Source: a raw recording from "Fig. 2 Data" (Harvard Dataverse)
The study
The authors characterize how long fluorescent proteins take to mature in living cells. In this experiment, three bacterial strains (E. coli, inferred) share an agarose microfluidic chip: mut1 and mut2 (inferred GFPmut1 and GFPmut2) and MG (inferred non-fluorescent MG1655 parent).

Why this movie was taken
It is one of 20 tracks cropped by the authors from 5 fields of one time-lapse, collected to follow the strains under shared conditions. It shows strain mut2, track 6 in field 1; the promoter is not recorded. The track is 100 µm long and 1.2 µm deep, with flow gutters at its ends (layout inferred). Medium is M9-based, logged temperature 34.5 (°C inferred). Top panel: phase contrast, cells dark. Bottom: GFP channel, same place and time, bright = more signal, including autofluorescence. 330 frames, one every 3 min (minutes inferred), 0 to 987 min; 0.099 µm per pixel. No stimulus or medium switch is recorded. Fluorescence was smoothed and background-subtracted per frame, with fixed contrast and no bleaching correction; uneven glow can remain. Loose cells outside the track may be another strain.

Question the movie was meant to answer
How do growth, division and GFP-channel signal of the cells in the track behave over time, and do they differ between cells?

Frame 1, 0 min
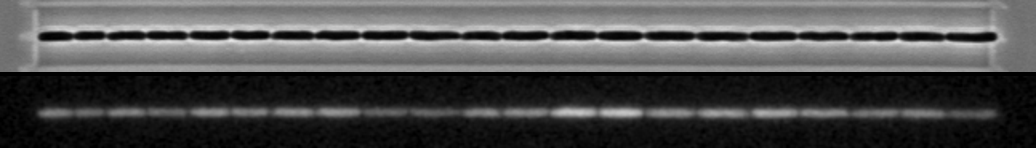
The system is a single-file lineage of *E. coli* (inferred) carrying a GFP reporter, probably GFPmut2, whose promoter is not recorded. Each rod lengthens by inserting new wall along its sides, copies and separates its chromosome, then builds an FtsZ-directed septum at midcell. New GFP must fold and oxidise its chromophore before it glows; GFPmut2 is known to do so within minutes. Because GFP is usually stable in *E. coli*, its concentration reflects synthesis balanced mainly against dilution by growth. Nutrients probably diffuse through the agarose, while growth should push the end cells into the flow gutters, so the track keeps sampling descendants of its inner cells.

The track is already full: about 20 phase-dark rods, roughly 3 to 5 µm long, lie pole to pole along some 92 µm, as expected for cells at different points in their division cycle. All give GFP-channel signal, filling each cell evenly as a soluble cytoplasmic protein would. Levels differ severalfold at most, and neighbours often match, notably a bright pair near the middle and a dim pair a few cells away. These are probably sisters that split one cytoplasm. One frame cannot show growth; the movie will test whether cells keep dividing and how long such differences persist.

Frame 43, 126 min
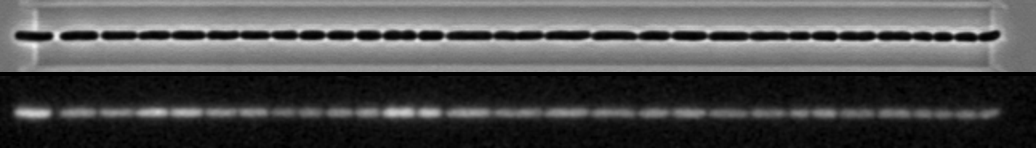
The lineage is growing in loosely synchronous waves of division while the track sheds the surplus. The occupied length stayed near 90 to 95 µm, but the number of rods rose from about 21 to 28 by 12 min, fell to 22 at 24 min, reached 32 at 36 min, dropped to 25 at 54 min and then stayed nearer 30. Mean length fell from about 4.4 to about 3.2 µm. The column's doubling time also lengthened from about 30 to about 38 min, so slower growth may have helped the cells settle at a smaller size, beyond the chance that many were due to divide early on.

Growth pushes the file both ways from a nearly stationary point, which moved from near one mouth to about two-thirds of the way along the track by 40 min. Cells beside it persist: everything now in the track traces back to about three neighbours seen at 0 min.

GFP-channel signal shows no sustained shared rise or fall, consistent with synthesis roughly keeping pace with dilution. Bright and dim cells cluster in neighbouring runs, supporting inheritance from a common mother. The bright rod at the track mouth traces back to a bright mid-track family, so it is on its way out rather than a stray from the gutter.

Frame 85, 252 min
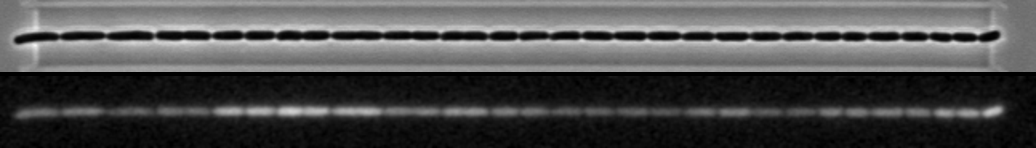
The lineage keeps making cells and losing them at both ends, and its survivors are narrowing to very few ancestors. The count held at about 28 to 32 until 190 min, then swung between about 26 and 31, so mean length stayed near 3.2 µm on average. The column doubled in roughly 33 to 38 min. The bright rod at the track mouth was gone within a few minutes, with dimmer cells in its place. Division splits GFP and volume together, so this points to turnover, not dimming. At the opposite mouth a dim cell bent into the gutter before vanishing by 231 min.

The nearly stationary point swung toward one mouth at about 150 min, returned to mid-track by 190 min and moved toward the other mouth after 230 min, carrying the file with it. Nearly every cell now present traces back to two adjacent cells at 126 min, and the bright run at 252 min to just one of them, about four doublings ago. Shared descent thus explains such runs, probably because daughters keep their mother's GFP concentration.

Mean GFP signal sank by about a quarter by 170 min and then partly recovered, so synthesis did not match dilution at every moment.

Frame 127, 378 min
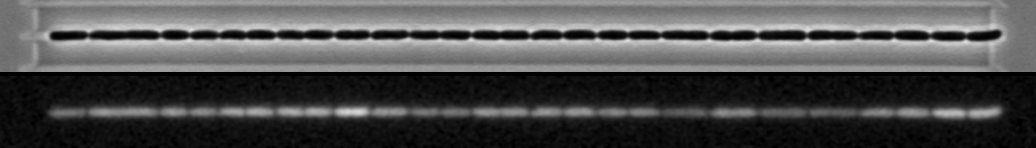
The cells keep elongating and dividing, with divisions clustered in time. About 29 rods at 315 min gave way to about 22 longer ones at 336 min, averaging roughly 4.2 µm, then about 28 shorter ones by 378 min, and the count cycles with a period near 30 min. The growth centre has been pinned about 25 µm from one mouth throughout, so its neighbours have taken over: nearly every cell at 378 min traces back to four adjoining bright cells at 252 min. Such close relatives would be expected to have cycles still loosely in phase.

One bright rod at 294 min became a bright adjoining pair in nearly the same place at 315 and 336 min. Its family lengthened about 2.5-fold in 42 min, a doubling time near 32 min.

At one mouth, an end cell bent outward at 315 min, and loose GFP-positive rods then appeared; all had cleared by 378 min.

Overall GFP rose slightly, from about 33 to 38 on the background-subtracted scale, because the bright family's descendants filled the track even while their own mean signal fell by about a third. High GFP is thus inherited but fades over a few divisions, probably as synthesis returns toward the average.

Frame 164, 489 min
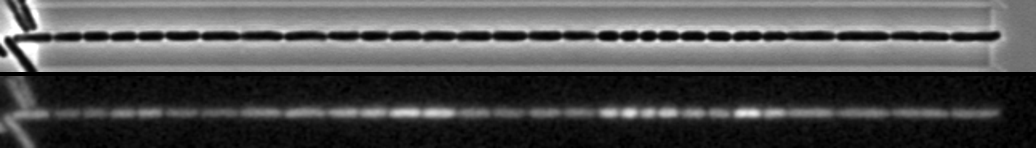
One sublineage has become small and slow while its neighbours keep fast growth. Two adjoining rods at 378 min, the brighter of them the brightest in the track, probably gave rise to four short cells by 396 min and eight by 453 min. Their combined length rose only from about 8.6 to 18 µm between 396 and 489 min, a doubling time near 90 min. An adjacent stretch of cells and a bright family just beyond it doubled in roughly 30 to 40 min. Because division outpaced elongation, the eight started at about 1.7 µm.

The slow cells kept this behaviour as the column slid past mid-track, with normal cells on both sides, so an inherited state (damage, metabolism or mutation) seems likelier than local starvation. Their GFP order (bright, intermediate, dim, fairly bright) persists through division. Slower dilution could raise GFP, but the dim pair and already bright ancestor argue against it alone.

At the opposite mouth, end cells enter the gutter, where loose GFP-positive rods, probably their relatives, now accumulate.

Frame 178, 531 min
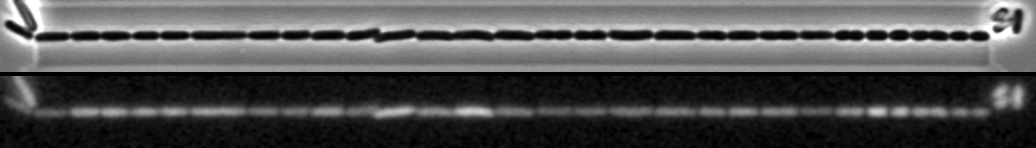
The slow sublineage is being displaced by its faster relatives. It slid about 23 µm toward a track mouth in 42 min: the normal cells beyond it left first, and by 531 min its own fairly bright and bright end members were in the gutter as short rods. Its bright inner cells and a dim pair remain, the latter now outermost.

While still whole, the family lengthened from about 18 to 22 µm (489 to 516 min), again doubling in roughly 90 min, so nearness to the mouth brought no visible rescue. That further favours an inherited state over local starvation. Position, more than fitness alone, sets who is lost here, because the faster growers leave too when outermost.

The bright mid-track family reached roughly 2.4 times its length, doubling in about 33 min. Its four probable descendants now differ, one outer cell being clearly dimmer, so inherited GFP similarity can fade within about a generation, probably through unequal synthesis. Poles there slip past each other, a likely sign of compression from growth.

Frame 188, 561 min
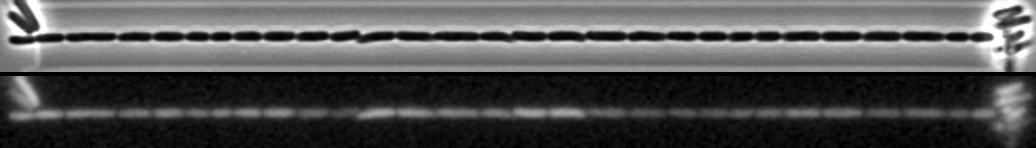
The slow sublineage has now been lost from the track, leaving only faster-growing relatives. Its bright inner cells reached the mouth by 540 min and its remaining members were gone by 546 min, pushed out within 15 min by growth of the cells behind them. The same mechanism holds: growth moves the column away from a nearly stationary point, here close to the slipped poles at the edge of the bright family. Cells on either side of it drift in opposite directions, so only those next to it keep descendants in the track.

The bright family's three inner cells lengthened together from about 11 to 21 µm, doubling in roughly 33 min. The brightest divided between 540 and 546 min into two similarly bright daughters, while the dimmer cell between the bright ones also doubled and stayed dimmer. GFP differences thus persist through division without an obvious growth cost.

Mean GFP in the track nevertheless fell by about a sixth. Loss of the bright slow cells contributed, but the bright family dimmed too, its brightest cell giving daughters about a quarter dimmer, so synthesis there is lagging behind rapid dilution.

GFP-positive rods crowd the gutter, changing arrangement repeatedly, so their ancestry is uncertain.

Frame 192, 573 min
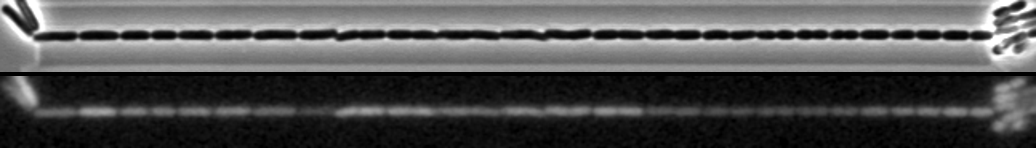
The bright family now holds the track's growth centre, so its inner members are best placed to persist. Its six probable members, four of them between the two slipped-pole junctions, lengthened together from about 21 to 29 µm in 12 min, a doubling time near 28 min. The pole between the second and third bright-family cells barely moved while flanking cells drifted apart, which refines my earlier placement of the stationary point at the family's edge. None has completed division, though the third is constricting.

Divisions are instead visible toward the more crowded gutter, where a fairly bright pair became four similarly bright short cells by 567 min and reached the mouth by 573 min. Every cell beyond it was expelled. At the other mouth, end cells also left, while a bright rod stayed lodged in the gutter.

The dim cell abutting the bright family stayed dim while growing about 1.35-fold, like its bright neighbour. Their GFP difference again shows no obvious growth cost, and probably reflects inherited expression history.

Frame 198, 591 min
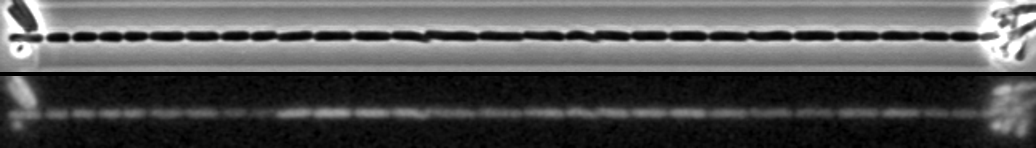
The bright family has completed a near-synchronous round of division and now fills almost half the track. Its six cells became about twelve while their combined length rose from about 29 to 44 µm, doubling in roughly 30 min. The two bright cells split first, giving four bright daughters by about 579 min. This timing fits cousins whose cycles have stayed in phase.

The dim member also divided, and its two daughters remain dim despite lengthening about 1.6-fold, against 1.5-fold for the four bright cells. The difference has thus crossed another division, again without an obvious growth cost. These dim daughters now flank or contain the growth centre: the pole on their bright side shifted under 1 µm, while the one on their far side moved over 2 µm the opposite way. The dim branch is therefore now well placed to persist. Poles have slipped past each other beside it, probably under compression.

Cells leave by both mouths, including the previous bright end cell and the short cells at the crowded end.

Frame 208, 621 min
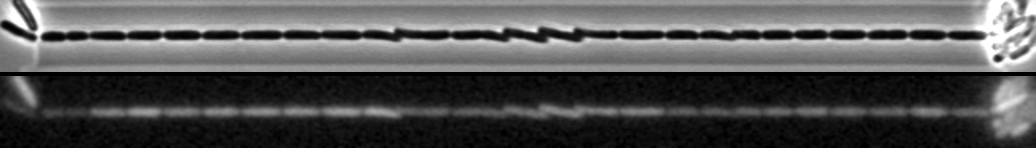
The family that held the growth centre has probably replaced nearly every other cell in the track. Its four bright cells became eight between 600 and 606 min, about 27 min after their previous division, and lengthened from about 14.5 to 29.5 µm by 621 min. The dim branch also went from two cells to four and lengthened 1.96-fold, so both double in roughly 30 min despite their GFP difference.

The bright-dim junction stayed almost still until 612 min, then moved about 3 µm outward, while the pole between the dim branch's two far daughters held its place. The growth centre has therefore shifted into the dim branch, favouring its persistence. Those far daughters now look brighter than their cousins, although overlap at their slipped poles may add signal.

Another very dim pair grew about 1.5-fold in 21 min, yet was pushed to the nearer mouth and partly lost: position, not slow growth, expelled it.

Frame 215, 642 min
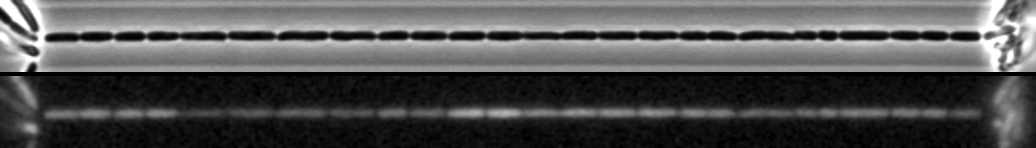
The growth centre has left the dim branch, so this family, favoured at 621 min, is now being pushed toward the less crowded mouth. Its far edge held still until 630 min, then moved about 5.5 µm by 642 min. The nearly stationary pole now lies several cells closer to the crowded gutter, where the column scarcely advanced in the last 3 min. Packed cells there probably resist expulsion, diverting growth the other way; slipped poles also straightened. Six of the eight bright cells were expelled; the inner two divided by 639 min, leaving four descendants.

The dim branch went from four to eight cells, its near half dividing by 624 min and its far half by 636 min. The farthest daughters are now the brightest in the track with no overlap, so the difference suspected earlier is real, if my tracing holds. They lengthened about 1.7-fold from 624 min, against 1.5-fold for the dim four, so slower dilution cannot explain it; unequal GFP synthesis probably does.

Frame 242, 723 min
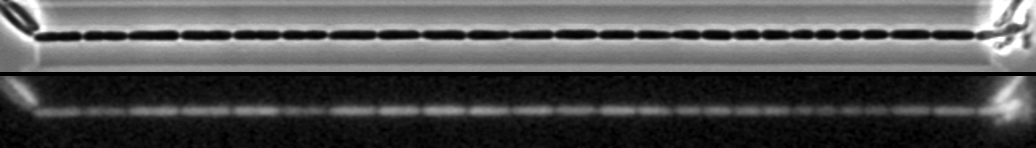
The growth centre has settled near the crowded gutter, and the brightest family has been swept out of the opposite mouth. That pair, the probable farthest daughters of the dim branch, grew from about 7 to 13 µm between 642 and 669 min, dividing to four, yet was gone by 684 min. High GFP thus came with fast growth but no protection.

Two short neighbours at 642 min, probably sisters, now flank the centre. Each produced four cells while lengthening about 4.6-fold, doubling in roughly 37 min. The pole between their clones drifted about 2.5 µm by 684 min, then held within about 0.5 µm, some 19 µm from the crowded mouth. Most growth therefore discharges through the freer mouth, supporting resistance from packed cells.

The clone nearer the crowded gutter is now dimmer, whereas at 684 min its sister clone was. Since the dimmer clone recently grew no faster, changing GFP synthesis probably explains this reversal better than dilution.

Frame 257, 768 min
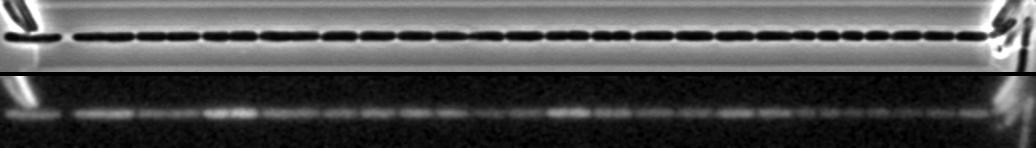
The two clones flanking the growth centre are taking over the track: probable descendants of the two short neighbours at 642 min rose from about a fifth of the column to over half. The pole between them stayed within about 0.5 µm for another 45 min, while cells beyond the inner clone were carried toward the freer mouth and released one after another.

Each clone divided from four cells to eight by about 762 min, but elongation differed. The inner clone lengthened from about 11 to 31 µm, doubling in roughly 30 min. The dimmer clone near the crowded gutter took roughly 36 min and remains short-celled. Slower dilution should raise its GFP, so its persistent dimness further supports lower synthesis.

GFP also diverged within the inner clone: four similar cells gave alternating dim, bright, dim and bright pairs despite comparable lengthening. Expression differences thus arose within about a generation and were then passed to daughters, although the brighter pairs are already somewhat unequal.

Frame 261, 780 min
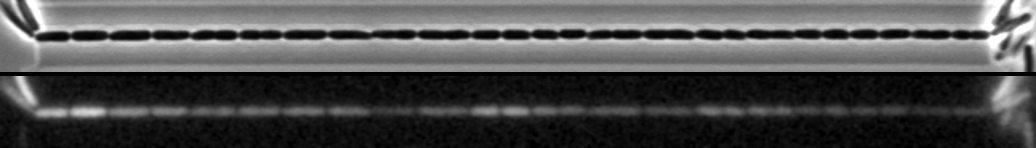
The growth centre remains pinned, and its two flanking clones have expanded from just over half to about two-thirds of the column. The pole between them stayed within roughly 0.1 µm, while outward displacement rose nearly in proportion to distance: about 7 µm for the inner clone's bright cell, about 16 µm for the bright pair now at the freer mouth. That is what growth spread along the whole file should produce. The end cells left in order, outermost first.

The inner clone lengthened from about 31 to 40 µm, doubling in roughly 31 min. The six remaining cells next to the centre in the dimmer clone grew only about 1.2-fold, doubling in about 40 min. Their slower growth without brightening again points to lower GFP synthesis.

The inner clone's brightest cell divided by about 777 min into two similarly bright daughters; its probable sister's daughters are both dimmer despite comparable lengthening. The expression difference has thus passed to the daughters, probably with the inherited cytoplasm.

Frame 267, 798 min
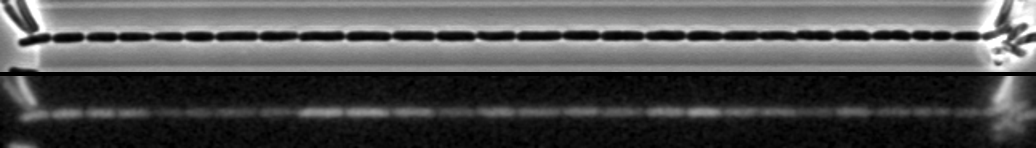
The inner clone is completing its takeover of the track. It lengthened from about 40 to 61 µm in 18 min, doubling in roughly 30 min, and now fills about two-thirds of the column by itself; with the dimmer clone it holds nearly 90%. The pole between them still has not moved appreciably, so this growth carried the inner clone's far edge about 21 µm toward the freer mouth. Cells beyond that edge kept growing, and at least two divided, but most were expelled, including the bright end pair.

The inner clone's roughly 16 cells elongated together, from about 2.5 to 3.8 µm on average, without a clear completed division. Shared recent birth probably keeps their cycles in phase, so a wave of divisions may be near.

The brightest pair grew about 1.6-fold, like the dimmer pair beside it, and stayed bright, so synthesis kept pace with dilution. Some dimmer probable sister pairs have become unequal, suggesting that expression diverges within one cycle. In the slower clone, the second cell from the centre now stands out brighter, so its low GFP is not uniformly fixed.

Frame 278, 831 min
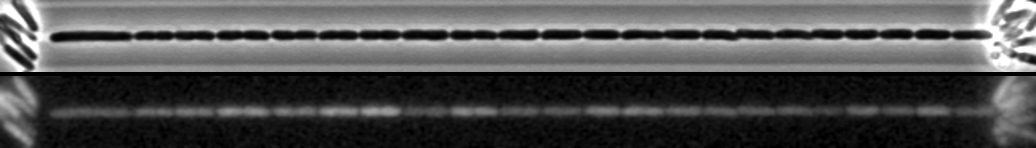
The two clones flanking the growth centre have now taken over essentially the whole track, so every cell descends from the two short neighbours seen at 642 min, if the tracing holds. The pole between them moved only about 0.5 µm until 822 min, then about 1 µm more toward the crowded gutter by 831 min, as the stationary point slipped about 7 µm into the inner clone. The inner clone reached the freer mouth by 804 min and then shed its own outer cells, including the brightest pair's four daughters by 825 min.

The expected division wave came between 804 and 810 min. One dim cell failed to divide, yet lengthened from about 3.6 to 7.7 µm, doubling in roughly 31 min like its neighbours. Its delay therefore lies in septation, perhaps from late chromosome separation or FtsZ assembly, rather than in growth.

The slower clone's two cells beside the centre became four but still lagged, doubling in about 37 min against about 30 min in the inner clone, so its modest slowness has lasted through another division.

GFP keeps diverging: of two sisters born dim in the inner clone, one brightened from about 819 min while both grew alike, which points to unequal synthesis rather than dilution.

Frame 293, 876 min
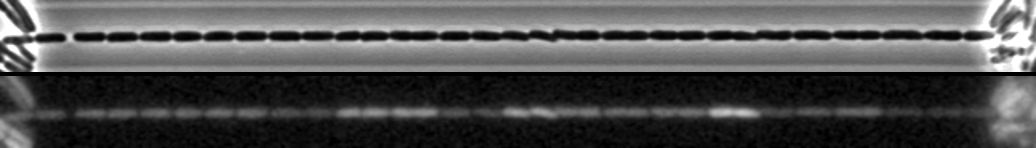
The growth centre is starting to shift within the inner clone, and one cell beside it has switched from dim to the brightest in the track. The column's nearly stationary slipped pole moved less than 0.3 µm until 861 min, then about 1.7 µm toward the crowded gutter by 876 min. The stationary point is now the inner pole of that brightest cell, which places it well to persist.

The cell probably came from a dim mother that divided by about 846 min. It brightened from 852 min while growing from about 2.6 to 4.5 µm, doubling in roughly 30 min, yet its probable sister stayed dim. Such fast dilution makes a burst of GFP synthesis likelier than slower growth, and another inner-clone cell brightened then divided similarly.

Cells beyond the pole lengthened more slowly, doubling in roughly 35 to 39 min, and remain mostly dim. The long undivided cell had left the freer mouth by 840 min, so whether it ever divided is unknown.

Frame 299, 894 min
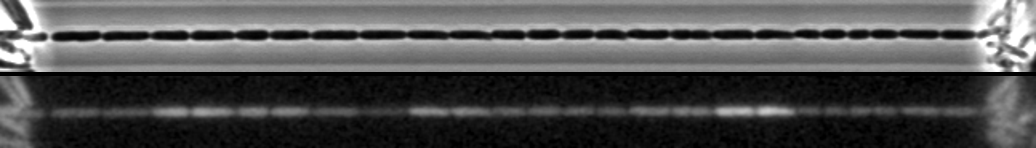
The growth centre has settled on the inner pole of the brightest cell, so that cell's family is now well placed to persist. This pole wandered less than about 0.6 µm, some 25 µm from the crowded mouth. The cell had divided by about 879 min into two similarly bright daughters, which together reached about 7.4 µm, doubling in roughly 28 min. They stayed the brightest in the track, so the dim-to-bright switch has been passed on and synthesis is keeping up with rapid dilution.

The bright family nearer the freer mouth grew just as fast but was carried about 17 µm outward, while most of the dim cells ahead of it were expelled.

On the other side, the dim cells beside the centre divided to four and still doubled in only about 35 to 40 min. A brighter cell beyond them, closer to the crowded gutter, divided and grew faster. Crowding or poor supply at that mouth therefore seems an unlikely cause of the dim cells' slowness; an inherited, perhaps temporary, difference is likelier.

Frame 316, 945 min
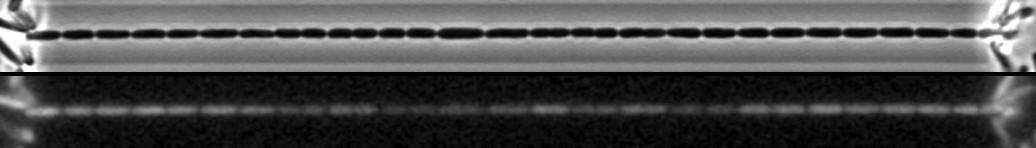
The growth centre has moved off the brightest family, which is now being pushed out through the crowded mouth; my expectation that it would persist was wrong. Its inner pole advanced about 16 µm by 936 min, while the other bright family's nearer pole moved a similar distance the opposite way. The nearly stationary point now lies among dimmer cells between them, some 36 µm from the crowded mouth rather than 25. Growth is therefore discharging more evenly, perhaps because the packed gutter cells gave way.

Both families were growing fast: the brightest doubled in roughly 30 min until 918 min, and the other went from two cells to eight by 936 min, doubling in about 28 min. The brightest family's GFP lead has faded over about one doubling, as expected if a burst of synthesis ended and growth diluted its product. A cell just inside that family probably brightened by about 918 min and then divided, so high and low GFP look like passing, briefly inherited states.

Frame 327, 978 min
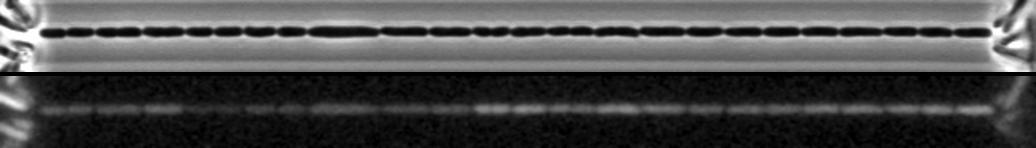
The growth centre is holding steady again, and a slow, unusually wide cell has become evident beside fast neighbours. One pole stayed within about 0.4 µm, roughly 38 µm from the crowded mouth, while cells on both sides moved outward and left. The last bright pair at that mouth was expelled between 966 and 972 min.

The wide cell lengthened only from about 4.5 to 6.7 µm without completing division, a length-doubling time near 58 min, while cells abutting both poles took roughly 31 min and divided. Because those neighbours share its surroundings, an internal fault is likelier than starvation, perhaps in MreB-guided wall elongation together with delayed septation; widening could hide some volume growth. Its GFP started low but rose by about a quarter per unit length, so its total signal nearly doubled. GFP synthesis has therefore kept going while lengthening slowed, and slower dilution can account for the rise.

At the growth centre, a dim cell lengthened nearly twofold yet brightened from about 972 min, consistent with another burst of GFP synthesis. A nearby bright pair also nearly doubled in length and stayed bright, so its synthesis is matching dilution.

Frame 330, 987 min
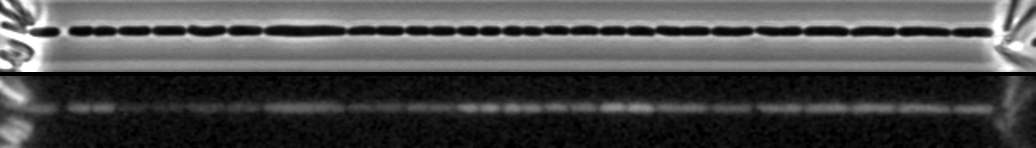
The file is still growing and shedding its end cells as the movie closes, and the recently brightened cell at the growth centre has passed its high GFP to two daughters. That cell lengthened from about 4.2 to 5.2 µm, doubling in roughly 28 min, and its halves are now separated and among the brightest in the track, so synthesis still matches or outpaces dilution. The pole held steady earlier drifted about 0.4 µm toward the crowded mouth, while one just inside it barely moved.

The wide cell again failed to divide, reaching about 7.7 µm, but its length-doubling time of roughly 43 min is closer to its neighbours' 31 to 34 min. Its delay now looks stronger in septation than in elongation. Its GFP per unit length rose by nearly a quarter in these 9 min even though it lengthened faster than before. Synthesis is therefore outpacing dilution in this cell, and its extra width, which did not increase, does not explain the rise.

At the crowded mouth, expulsion briefly left the entrance empty; growth refilled it within 3 min, and another cell then left.

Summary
The track works as a self-pruning lineage. Rods elongate, divide and push the file outward from a nearly stationary growth centre, and the end cells fall into the gutters. About 20 rods at 0 min became about 30 shorter ones by 126 min, with the count swinging between roughly 21 and 36 in loosely synchronous division waves about every 30 min while the track stayed full. Most traced families doubled in length in about 28 to 40 min. One short-celled sublineage needed about 90 min and was expelled by 546 min, but fast, bright families were expelled too, so position largely decided survival, as models of open one-lane channels predict (PMC10718426). The centre sat about 25 µm from one mouth from about 252 to 400 min, drifted to mid-track by 600 min, jumped close to the crowded gutter by 650 min, and moved back toward mid-track between about 825 and 900 min. Takeover repeated: by 378 min nearly all cells traced to four neighbours at 252 min, by 831 min to two at 642 min, and by 987 min to two at 831 min. Bright and dim states passed to daughters, but sisters could diverge within about one generation, and bright families faded toward the average over a few doublings.

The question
The movie answers this partly. It clearly shows sustained growth, division and turnover, with division waves near 36, 315, 591 and 804 to 810 min. Cells do differ: at 531 min the slow family's short rods lie near one mouth, and at 987 min a long, wide, undivided cell sits among normal ones. GFP varies about 2.5- to 4.5-fold across the track at the times sampled, usually without an obvious growth cost. All cells kept a signal, but the track mean was not constant: it dipped by about a quarter near 170 min, recovered to a peak near 489 min, fell by nearly a third by 573 min as a bright family filled the track and dimmed, and ended at little more than half its peak. The non-fluorescent strain in the same field gives only about a tenth of the early signal and fell far less, so much of the decline is probably real GFP; weaker synthesis, faster dilution and descent from few cells cannot be separated, and some bleaching remains possible. A second mut2 track dipped at the same early time. Tracing is good at 3 min steps but less secure early on. One strain under steady conditions measures neither GFP maturation nor strain differences.

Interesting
First, a dim cell became the track's brightest from 852 min while doubling in about 30 min. Its daughters inherited the brightness, and the lead faded by about 945 min. This suggests a burst of GFP synthesis; I am fairly confident. A second constitutive reporter and mRNA counting would separate promoter-specific bursts from global changes.

Second, the slow sublineage (396 to 546 min) kept dividing at small size beside fast neighbours. An inherited state such as damage, altered metabolism or mutation seems likelier than local starvation, with moderate confidence. Recovering and regrowing such cells, then sequencing them, would test heritability.

Third, septation sometimes failed while growth continued: one cell reached 7.7 µm by 831 min at a normal rate, and the wide cell reached a similar length by 987 min after slower lengthening, with GFP synthesis continuing. The failure is clear, but the cause is unknown. Labelled nucleoids, FtsZ and an SOS reporter would distinguish late chromosome separation, faulty ring assembly and DNA damage; labelled MreB would test the widening.

